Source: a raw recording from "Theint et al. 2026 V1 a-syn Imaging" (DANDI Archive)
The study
Thy1-jRGECO1a mice were injected in primary visual cortex (V1) with alpha-synuclein pre-formed fibrils, which seed aggregates, or a control solution, then imaged awake through a cranial window over the following months.

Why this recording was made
It is one of many sampling spontaneous and visually evoked activity; it was not chosen for what it shows and may be uneventful. Awake, head-fixed, 4 months after injection; fibril or control not stated. Upper-layer V1, 200 µm deep. Left: jRGECO1a fluorescence, brighter when neurons and their processes fire; aggregates are not reported. Right: same field, dF/F against each pixel's 30th percentile, 0% black to +70% white; faint flickering grain is photon noise. By protocol, gratings in one of 8 directions appeared for 1 s with 3 s gray between; onsets and directions are not in the file. A 59.6 s excerpt, 150 frames about 0.4 s apart, each averaging 4 raw frames (10 Hz), rigidly aligned, smoothed, fixed contrast. Pixels 1.1 µm. Motion in depth and bleaching uncorrected; view may be rotated or mirrored.

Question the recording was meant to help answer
How does cortical alpha-synuclein pathology affect spontaneous and visually evoked neuronal activity?

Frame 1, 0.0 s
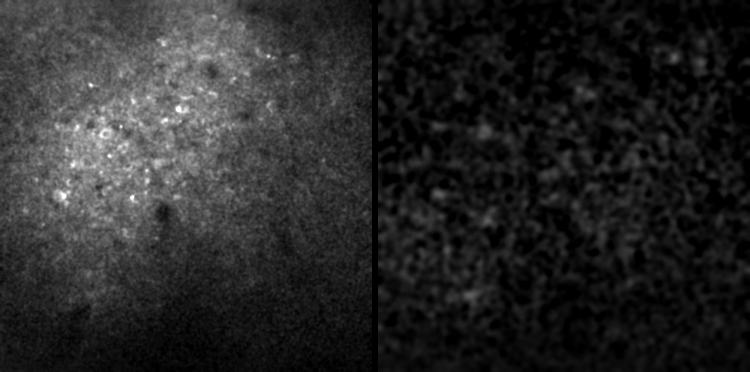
These are layer 2/3 excitatory neurons of mouse V1, their cell bodies set in a dense neuropil of dendrites and axons. Thy1 drives jRGECO1a mainly in pyramidal cells. When one fires, calcium enters through voltage-gated channels, binds the sensor and raises its fluorescence within tens of milliseconds. In layer 2/3 of anesthetized Thy1-jRGECO1a mice the signal then halved in about 110–180 ms (PMC6181368), so each frame here blurs together the spikes of a burst, and a cell that stops firing can lose most of its signal by the next frame. In healthy V1, a grating recruits a sparse subset of cells tuned to its direction, the neuropil responds more reliably than single somata (PMC5519560), and running and arousal change the gain of the whole network. The experiment asks whether seeded alpha-synuclein, which accumulates at presynaptic terminals and in cell bodies, alters this balance, but neither aggregates nor the treatment group can be read from these images.

At this moment the network is mostly quiet. A few somata stand out at rest, some as rings because the sensor is largely kept out of the nucleus, and dark gaps are probably vessels or unlabelled cells. Resting brightness mixes expression with calcium, so it is not itself evidence of firing. In dF/F only a few soma-sized spots rise weakly above the noise, including one ring-shaped soma inside the cluster, perhaps sparse firing, over a faint diffuse neuropil signal.

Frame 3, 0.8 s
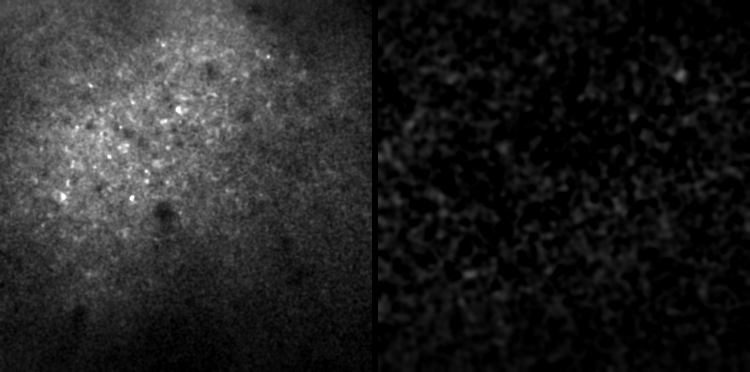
Several neurons probably fire briefly, with activity passing from one set of cells to another. One resting-bright soma at the edge of the labelled cluster and a second nearby are weakly raised at 0 s, reach about 25–30% dF/F at 0.4 s and fall to 10% or less by 0.8 s. In Thy1-jRGECO1a neurons calcium signals can halve within 0.2 s, so a small spike burst followed by ordinary clearance explains a loss this quick.

Meanwhile the ring-shaped soma that was prominent at 0 s fades from the fluorescence view as its own weak dF/F signal decays, and another soma a little deeper in the cluster becomes clearer as its dF/F reaches about 20%. The sensor is dim at rest, so a pyramidal cell may stand out only while it carries calcium. The vessel and the brightest inert structures keep their place and brightness, so an exchange of active cells is more likely than movement through the focal plane, although a small shift cannot be excluded.

Diffuse neuropil signal falls across the field over this interval. That could be the tail of an earlier response, but no new broad rise suggests a grating here.

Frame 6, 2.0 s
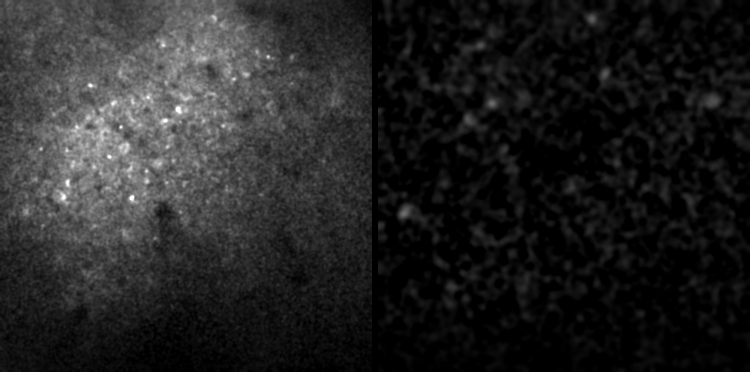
A sparse set of layer 2/3 neurons probably fires over this interval, with staggered onsets rather than in one synchronous burst. Two soma-sized dF/F signals on the flank away from the brightest cluster appear at 1.2 s and are still detectable at 2.0 s. By 1.6 s a close pair within the cluster and a soma near its upper edge join them, then dim without vanishing, while the soma that emerged at 0.8 s stays weakly raised. The sensor clears quickly in these mice, so persistence over two or three frames suggests continued or repeated low-rate spiking rather than the leftover of one burst. A further cell at the cluster's outer margin brightens only at 2.0 s.

Neuropil in the cluster rises slightly at 1.6 s and falls back, so broad recruitment is not evident. A weak, selective grating response and spontaneous firing both remain possible. The vessel and the inert bright structures show no consistent change, so refocusing is not needed to explain these signals.

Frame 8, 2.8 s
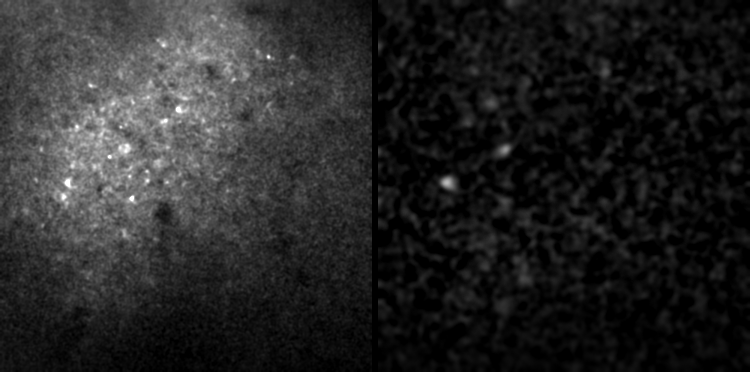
Two neurons within the labelled cluster now give the strongest calcium signals so far, while the cells active earlier are recovering. One, a ring-shaped soma weakly raised since 0.8 s, climbs at 2.4 s and reaches about 40% dF/F at 2.8 s, as expected if continued or repeated spiking adds calcium faster than the cell clears it. The other, a resting-bright soma near the cluster's outer side, jumps only at 2.8 s, so the two do not start together. The earlier close pair fades gradually, which suggests its firing tapers off, whereas the outer-margin cell that brightened at 2.0 s is gone by 2.4 s, a loss quick enough to be calcium clearance after a single brief burst.

The neuropil shows no matching rise, so activity still looks sparse; a grating response in a few tuned cells and spontaneous firing remain indistinguishable. The inert bright structures hold their brightness and the vessel its outline, so both somatic increases are more likely firing than refocusing.

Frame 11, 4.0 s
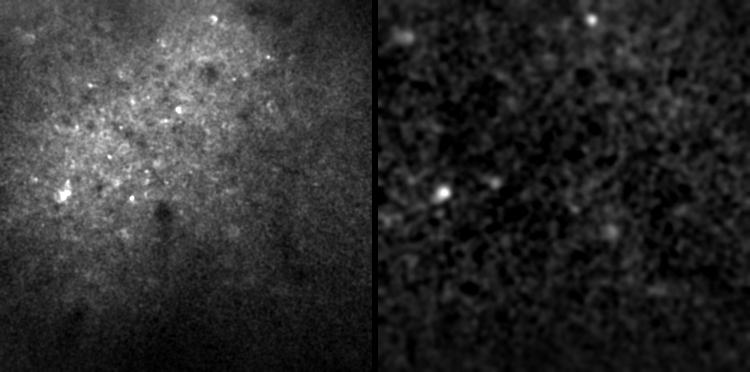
The whole field of neuropil brightens abruptly at 3.2 s, the first event here that looks like a shared input such as a grating, and a new group of layer 2/3 neurons fires with it. Neuropil dF/F in the cluster jumps from about 3% to 12% within one frame, then subsides to roughly half that by 4.0 s. The increase scales with the local sensor fluorescence and is small in dim cortex, and the inert bright structures do not brighten, so uniform screen light or a general gain change is a poor explanation. Axons and dendrites driven together fit better; whether by a grating or by arousal one event cannot say.

A soma at the cluster's outer side, just beside the resting-bright cell from 2.8 s, jumps to the strongest dF/F so far and stays high through 4.0 s, suggesting continued firing. A cell farther out rises with it and fades by 4.0 s, and a soma at the cluster's lower margin is raised only at 3.2 s. Two cells away from the cluster appear at 3.6 s and persist, while one near the edge of the field peaks only at 4.0 s.

The ring-shaped soma and the cell beside the new one lose their signals within one frame, which quick calcium clearance can explain if their firing stops as the new group starts.

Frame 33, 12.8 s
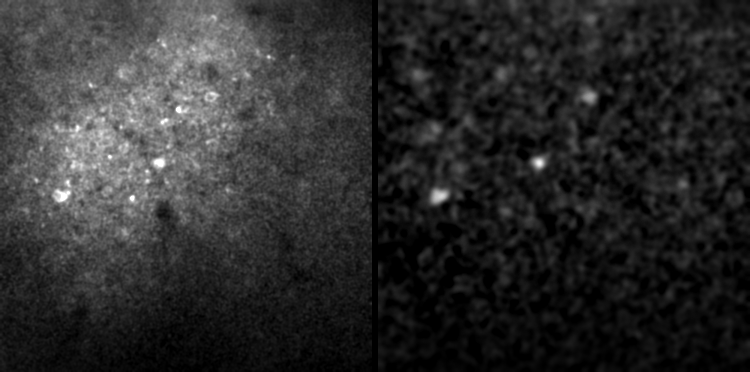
The field-wide neuropil response now recurs every 4 s, so repeated gratings probably drive layer 2/3. After 3.2 s it returns at 7.2 and 11.2 s, each time jumping within a frame, lasting about 1.2 s and collapsing by 8.4 and 12.4 s. That rhythm and duration suit a 1 s grating every 4 s, although onset times are missing.

Separate neurons fire in the gaps. As the first response ends, a soma at the cluster's upper edge, the ring-shaped soma and a central soma above the presumed vessel are active at 4.4–5.2 s, and 5.6–6.8 s is almost silent. A soma near the upper margin fires at 7.6–8.0 s, late in the second response, while another near the field's edge fires at 9.6–10.8 s, before the third.

The outer-side soma that led the first response probably fires again. It rises strongly at 10.8 s, slightly ahead of the neuropil, peaks at 11.2 s and stays bright through 12.0 s. It falls to a remnant at 12.4 s, as the neuropil response ends, and returns at 12.8 s. The inert bright structures barely change across these frames, so clearance followed by new firing explains this better than depth motion. The central soma also fires at 12.8 s, and a ring-shaped soma toward the cluster's upper edge begins to rise.

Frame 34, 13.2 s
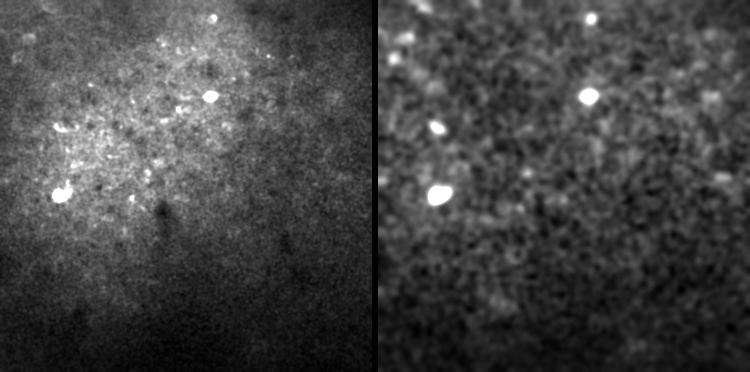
Several layer 2/3 neurons probably fire together here, in the broadest co-activation and largest neuropil response so far. The outer-side soma, already active, climbs to its strongest signal, as expected if new spikes add calcium before the earlier load is cleared. The ring-shaped soma toward the cluster's upper edge, modestly raised at 12.8 s, becomes a bright, filled body; strong calcium signal plus display saturation could hide its dim nucleus, but so could a slice through the cell's cap. Smaller somata above each of these cells brighten too, as do two near the field corner.

Neuropil dF/F rises with them to about 20% in the labelled tissue, well above the 8–12% of the earlier responses. It peaks 2 s after the rise at 11.2 s, half a cycle off the 4 s rhythm and about 1 s after a grating starting then would have ended. A grating-onset response is therefore unlikely, and arousal, running or a delayed response is more plausible.

The central soma above the vessel loses about half its signal in one frame, no faster than calcium clearance allows, so it probably fired briefly at 12.8 s. The inert bright structures dim only slightly, so a small movement may add to these changes but is unlikely to produce them.

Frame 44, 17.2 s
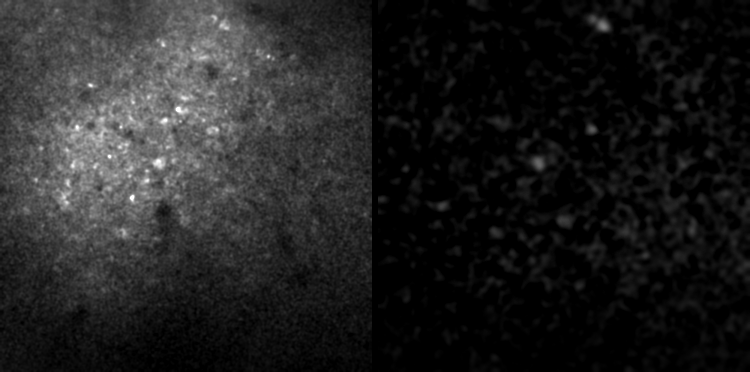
The broad co-activation ends, and one central soma beside the presumed vessel takes over as the clearest active neuron. The outer-side and upper ring-shaped cells stay very bright at 13.6 s, fall to moderate signal by 14.0 s and to weak remnants by 14.4 s, and both show dim nuclei again. Each loses at least half its dF/F per frame once the fall begins, alongside the neuropil, which calcium clearance can account for.

The central soma holds about 40% dF/F from 14.0 to 14.8 s, rises to about 54% at 15.2–16.0 s, is still strong at 16.4 s and drops to about half that by 16.8–17.2 s. The sensor would empty within a frame or two without spikes, so this neuron probably keeps firing for more than 2 s.

A fourth field-wide neuropil response on the 4 s rhythm spans 15.2–16.0 s and collapses by 16.4 s. The central soma is highest during it, so a grating may add to its firing, but it was active beforehand. Few neighbours are recruited. Two ring-shaped cells bright at 14.4 s and gone by 15.2 s could have fired briefly.

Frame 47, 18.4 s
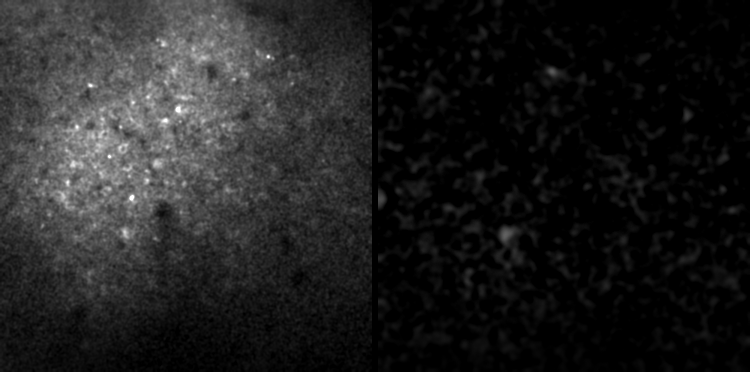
Layer 2/3 falls into its quietest spell in several seconds, with no co-activation and only one weak candidate cell emerging at the end. The faint somatic dF/F signals left at 17.2 s, including one in the middle of the labelled cluster, sink into the background by 17.6–18.0 s, as calcium clearance without new spikes would predict. The vessel and the inert bright structures do not dim over the same frames, so refocusing is not needed to explain the loss.

At 18.4 s a soma at the cluster's lower margin, near the presumed vessel, rises modestly in dF/F and fluorescence. It was visible before, so a small spike burst is plausible, but one weak frame is close to noise.

Neuropil shows only flicker-sized changes. The lull follows the 15.2–16.0 s response and ends before another would be due on the 4 s rhythm, so it most likely falls within a gray period. Then it shows low spontaneous activity rather than a failure to respond.

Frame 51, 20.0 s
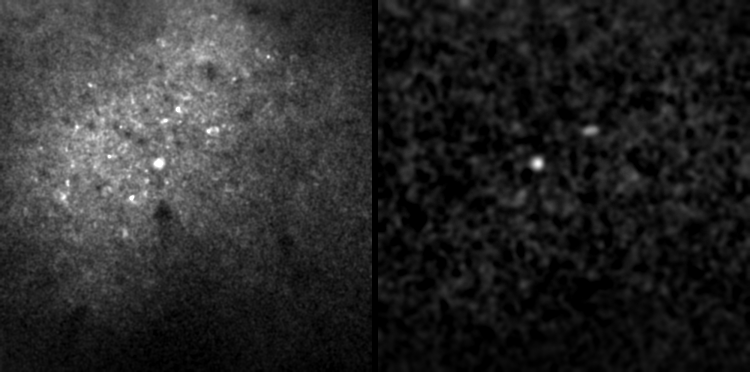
One layer 2/3 neuron ends the lull with what is probably a genuine spike burst, as the fifth field-wide neuropil response on the 4 s rhythm begins. The central soma just above the presumed vessel, most likely the cell active around 14–16 s, is faint but in focus at 18.4 and 18.8 s. It jumps at 19.2 s, peaks at 19.6 s and is slightly dimmer but still strong at 20.0 s: rapid calcium entry, then continued firing or the start of clearance. The vessel and nearby bright structures stay in place, so refocusing is a poor explanation.

Neuropil dF/F in the cluster reaches about 7%, weaker than at 3.2 s, and stays raised through 20.0 s. The central cell's burst fits this response, and its last peak came 4 s before, but it did not join the responses at 7.2 or 11.2 s. Direction tuning could explain that, and so could chance overlap with spontaneous bursting.

Somatic recruitment stays sparse. The lower-margin candidate from 18.4 s is weaker at 18.8 s and then lost. A soma beside it lights up only at 19.2 s, as it did in the first frame of the responses at 3.2, 11.2 and 15.2 s, so it is a good candidate for a grating-onset cell. A small elongated cell body on the vessel-opposite side brightens at 20.0 s, too recently to judge.

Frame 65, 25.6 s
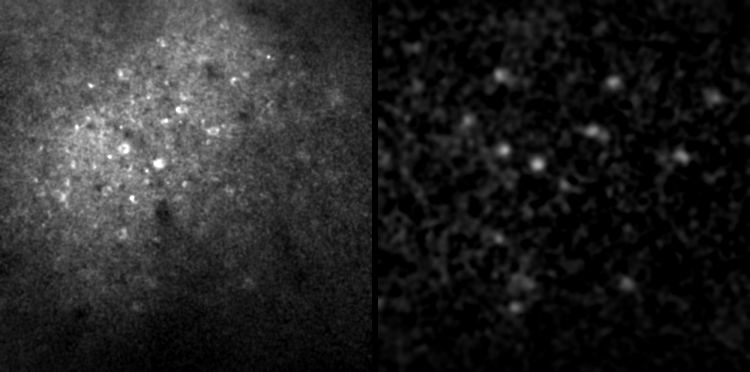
About ten layer 2/3 neurons probably fire nearly together here, the second broad co-activation after 13.2 s. Before it, the central soma above the vessel fades at 20.4 s, fires again at 20.8–21.2 s and clears by 22.0 s, and little somatic activity remains by 24.8 s. At 25.2 s it rises again along with a nearby ring-shaped soma and scattered cells across the field. Most are still raised at 25.6 s, even as the surrounding neuropil darkens, which favours calcium in those cells over a field-wide brightness change. The inert bright structures are unchanged, so refocusing is unlikely to have produced the onset. The ring-shaped, central and upper-edge somata were also active together near 4.4–5.2 s, so this may be a recurring group.

The elongated cell from 20.0 s, absent by 21.6 s, has signal again at 25.6 s, making it a better candidate for firing.

A sixth neuropil response on the 4 s rhythm, at 23.2–24.0 s, brings only weak somatic signals, and the central cell is silent in it, so it does not follow every grating. The co-activation comes 2 s after that response begins, the same half-cycle offset as at 13.2 s. Shared drive between gratings, from arousal or running, or a late response fits better than grating onset.

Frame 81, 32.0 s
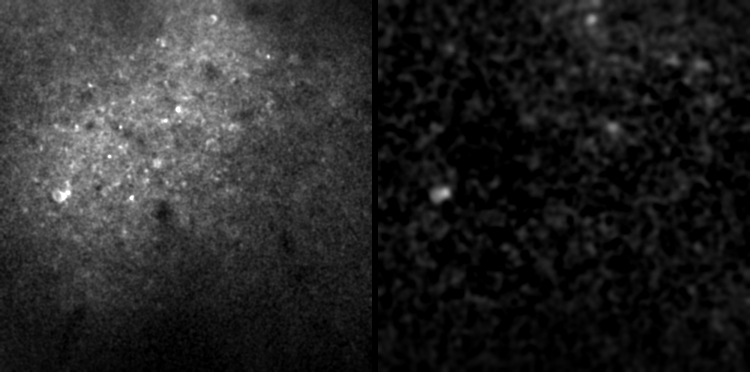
Layer 2/3 responds twice more on the 4 s rhythm, once strongly and once weakly, with a quiet gap between. Most cells active at 25.6 s have faded by 26.8 s, as expected once firing stops and calcium is cleared. At 27.2 s neuropil dF/F in the cluster jumps to about 12%, as strong as at 3.2 s, and a soma on the outer flank brightens with it. The central soma above the vessel fires a short, strong burst at 27.6 s and has lost half its signal by 28.0 s. A soma away from the cluster is bright at 28.0 s but only a faint remnant at 28.4 s, when the neuropil response has also ended, so clearance at the end of the drive is enough to explain the loss.

From 28.4 to 30.8 s only weak or brief somatic signals appear. At 31.2 s the neuropil rises by only about 3–4%, the weakest response so far, and the lower-margin soma that tends to mark onsets lights up again.

Near 31.6 s the soma at the cluster's outer margin begins to brighten, and by 32.0 s it is strong along with an adjoining body. It is probably one of the outer-side cells active earlier, and calcium entry fits better than refocusing because the vessel stays in place. A ring-shaped cell near the field's edge rises at 31.6–32.0 s; a third appears only at 32.0 s. Responses of such different size could reflect direction or brain state.

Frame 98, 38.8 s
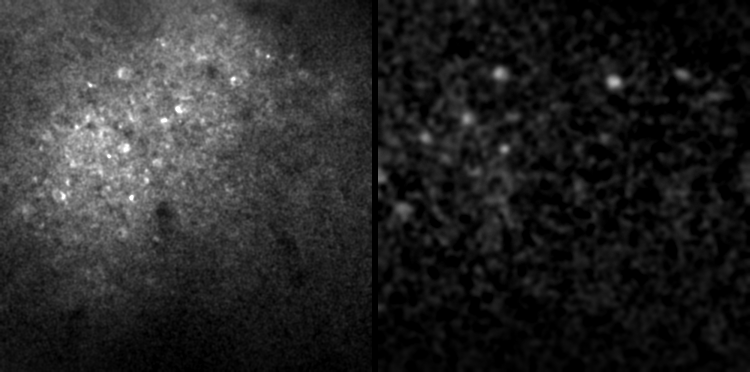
About six layer 2/3 neurons probably fire together at 38.0–38.8 s, after a lull. A soma at the cluster's upper edge, faint at 37.6 s, is strong at 38.0–38.4 s and dimmer by 38.8 s, consistent with calcium loading and then early clearance. A cell farther along that edge stays strong, two on the cluster's flank persist, and one inside the cluster keeps climbing, so peaks are staggered. At 38.4 s these signals stand out against still-dark neuropil, and the vessel holds its place, favouring firing over a field-wide shift. The neuropil rises modestly only at 38.8 s.

Earlier, at 35.2–36.0 s, the ninth neuropil response on the 4 s rhythm brings back the outer-side soma. Its signal is absent at 34.8 s, builds through 36.0 s while the neuropil is already fading, and is nearly gone at 36.4 s. It therefore does not simply follow field brightness, and firing during the response, then clearance, is likely. A soma near the field corner joins at 35.6 s.

The later group starts nearly 3 s after that response began, in what should be gray screen. Its upper-edge, flank and inside cells were also among those active together near 4.4–5.2 and 25.2 s. A recurring group that fires between gratings, spontaneously or with arousal, fits better than direct visual drive.

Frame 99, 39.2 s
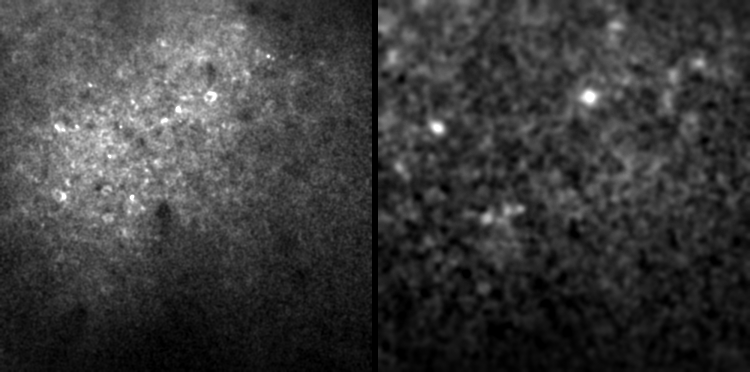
Layer 2/3 probably switches from one active group to another as the tenth neuropil response on the 4 s rhythm begins. Neuropil dF/F in the cluster jumps from about 6% to 15% in one frame. Two neurons light up with it, a ring-shaped soma near the upper edge and a small one on the opposite flank, both at about 70% dF/F. Both were also bright in the co-activation at 13.2 s, so they may share input.

The somata prominent at 38.8 s, including the strong one along the cluster's upper edge and the one still climbing inside it, lose roughly a third to four fifths of their dF/F within 0.4 s and sink into the brighter neuropil. Halving times of 110–180 ms in this line (PMC6181368) make that ordinary clearance if their firing stops, and their dim resting sensor explains why the bodies fade from the fluorescence view. A grating that excites some cells while inhibition quiets others could produce such an exchange, but inhibition is a guess.

The vessel and the small inert bright structures stay put and keep their brightness, which argues against both a sideways shift and a large change in depth. A small movement timed to the stimulus remains possible, but the firing I inferred at 38.0–38.8 s does not depend on it.

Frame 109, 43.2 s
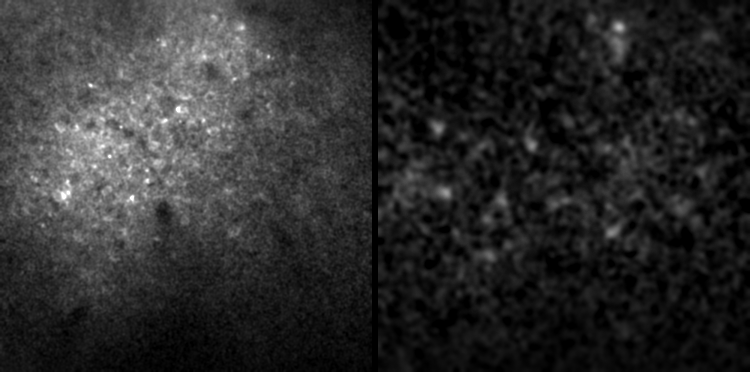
The tenth neuropil response ends, layer 2/3 goes quiet for about 3 s, and the eleventh begins at 43.2 s. At 39.6 s the ring-shaped soma and its opposite-flank partner are already fading, while a soma at the tissue's upper margin turns strong and holds through 40.0 s. It fired in the later part of the responses at 7.2 and 27.2 s too, so it may be a grating-driven cell with a delayed peak. By 40.4 s only a trace of it remains and neuropil dF/F is near zero. This is the same collapse about 1.2 s after onset that closed the earlier responses, and with fast calcium clearance the end of visual drive explains it without depth motion.

Until 42.4 s activity is minimal. One mid-cluster soma brightens modestly at 42.0 s and fades at 42.4 s, with another weak soma detectable in both frames; small spike bursts are plausible.

At 43.2 s the upper-margin and flank cells return in the same frame as the neuropil. They also rose with earlier responses, so they probably fire again with shared input. Eleven rises spaced 4 s apart make grating drive the likeliest cause, although the stimulus record is missing.

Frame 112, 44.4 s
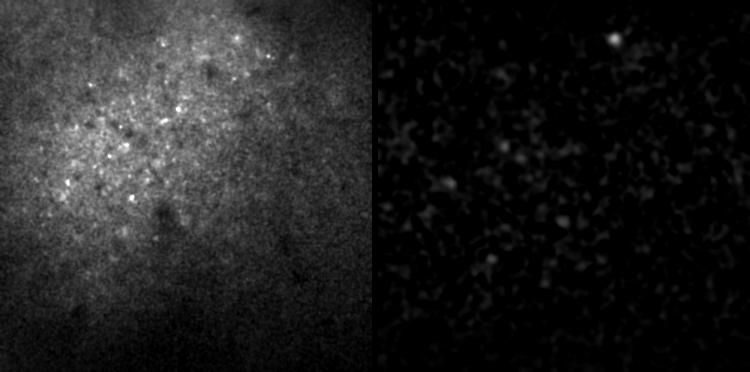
As the broad neuropil signal ebbs, layer 2/3 activity probably narrows to a few cells, with one upper-margin neuron standing out. By 43.6 s the soma that was bright at the upper margin is fading, while one just beside it and a second neighbour turn strong. The neighbour dims at 44.0 s and is gone by 44.4 s, as does a close pair on the flank, a stepwise fall that suits calcium clearance after brief firing.

The first of these two cells falls to a trace at 44.0 s, then returns strongly at 44.4 s against the lowest neuropil dF/F of the interval. The sensor clears quickly enough for these to be two separate bursts, and the vessel and inert bright structures do not change, so focus slipping off and back is less likely. Its second rise comes after the neuropil response has ended, so the cell does not simply follow shared input.

A mid-cluster soma brightens modestly by 44.4 s, too recently to judge. The neuropil subsides about 1.2 s after its onset, the same time course as the ten earlier responses, as expected when a 1 s grating goes off and its drive to axons and dendrites stops.

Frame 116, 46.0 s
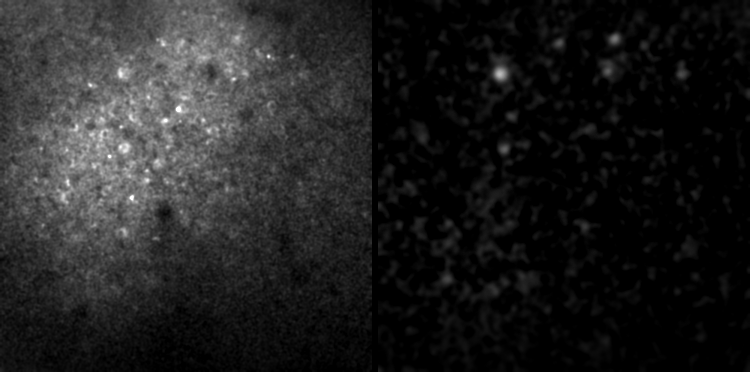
The upper-margin neuron probably completes a genuine spike burst, followed by a staggered handful of other layer 2/3 cells. Its dF/F climbs from 44.4 s, saturates the display at 44.8–45.2 s, eases at 45.6 s and is weak by 46.0 s. This course suits sustained calcium entry followed by clearance. The climb at 44.8 s happens while the neuropil is nearly dark, which strengthens the new-burst reading over simple return to focus.

A mid-cluster ring-shaped soma rises at 45.2–45.6 s and then fades, while a close pair beneath the upper-margin cell peaks at 45.6 s. A soma at the cluster's upper edge starts only at 45.6 s and is strongest at 46.0 s. It and the ring-shaped soma also fired together near 4.4, 25.2 and 38.8 s, each time outside the neuropil responses. Two flank cells bright only at 45.2 s are weaker candidates.

These onsets come about 2 s after the 43.2 s neuropil rise, so one shared grating onset is unlikely to explain both; spontaneous firing remains plausible.

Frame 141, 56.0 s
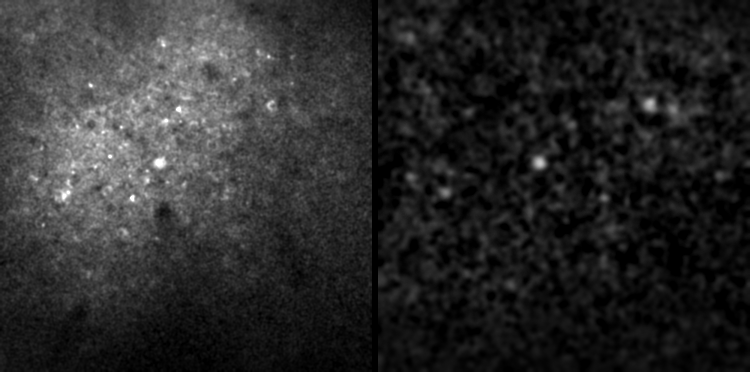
Layer 2/3 passes through a third broad co-activation, then returns to sparse, alternating firing. Neuropil responses continue on the 4 s rhythm at 47.2, 51.2 and 55.2 s. After the first, the central soma above the vessel fires at 48.8 s, two upper-margin somata at 49.2 s, and the outer-side soma strongly at 50.0–50.4 s.

At 51.2–51.6 s about fifteen cells are active and cluster neuropil reaches about 14%. The ring-shaped soma near the upper edge and its opposite-flank partner lead it, as at 39.2 s, and with the outer-side soma they repeat the trio of 13.2 s, so these cells may share input. This event starts on the rhythm, which fits a grating adding to an already raised state. The inert bright structures dim by about 15% over 50.8–51.6 s, so tissue movement, perhaps from running, is more likely here than at earlier events. By 52.4 s the field is dark.

A soma just above the vessel and the outer-side soma rise at 53.2 s, dim by 54.0 s, and the first is gone by 54.4 s, suiting brief firing. On the opposite flank one cell rises at 54.4 s and its ring-shaped neighbour by 55.2 s. At 56.0 s the first fades while the neighbour stays strong, which favours separate calcium loads over a shared focal shift. The central soma jumps again at 56.0 s, as the 55.2 s response ebbs.

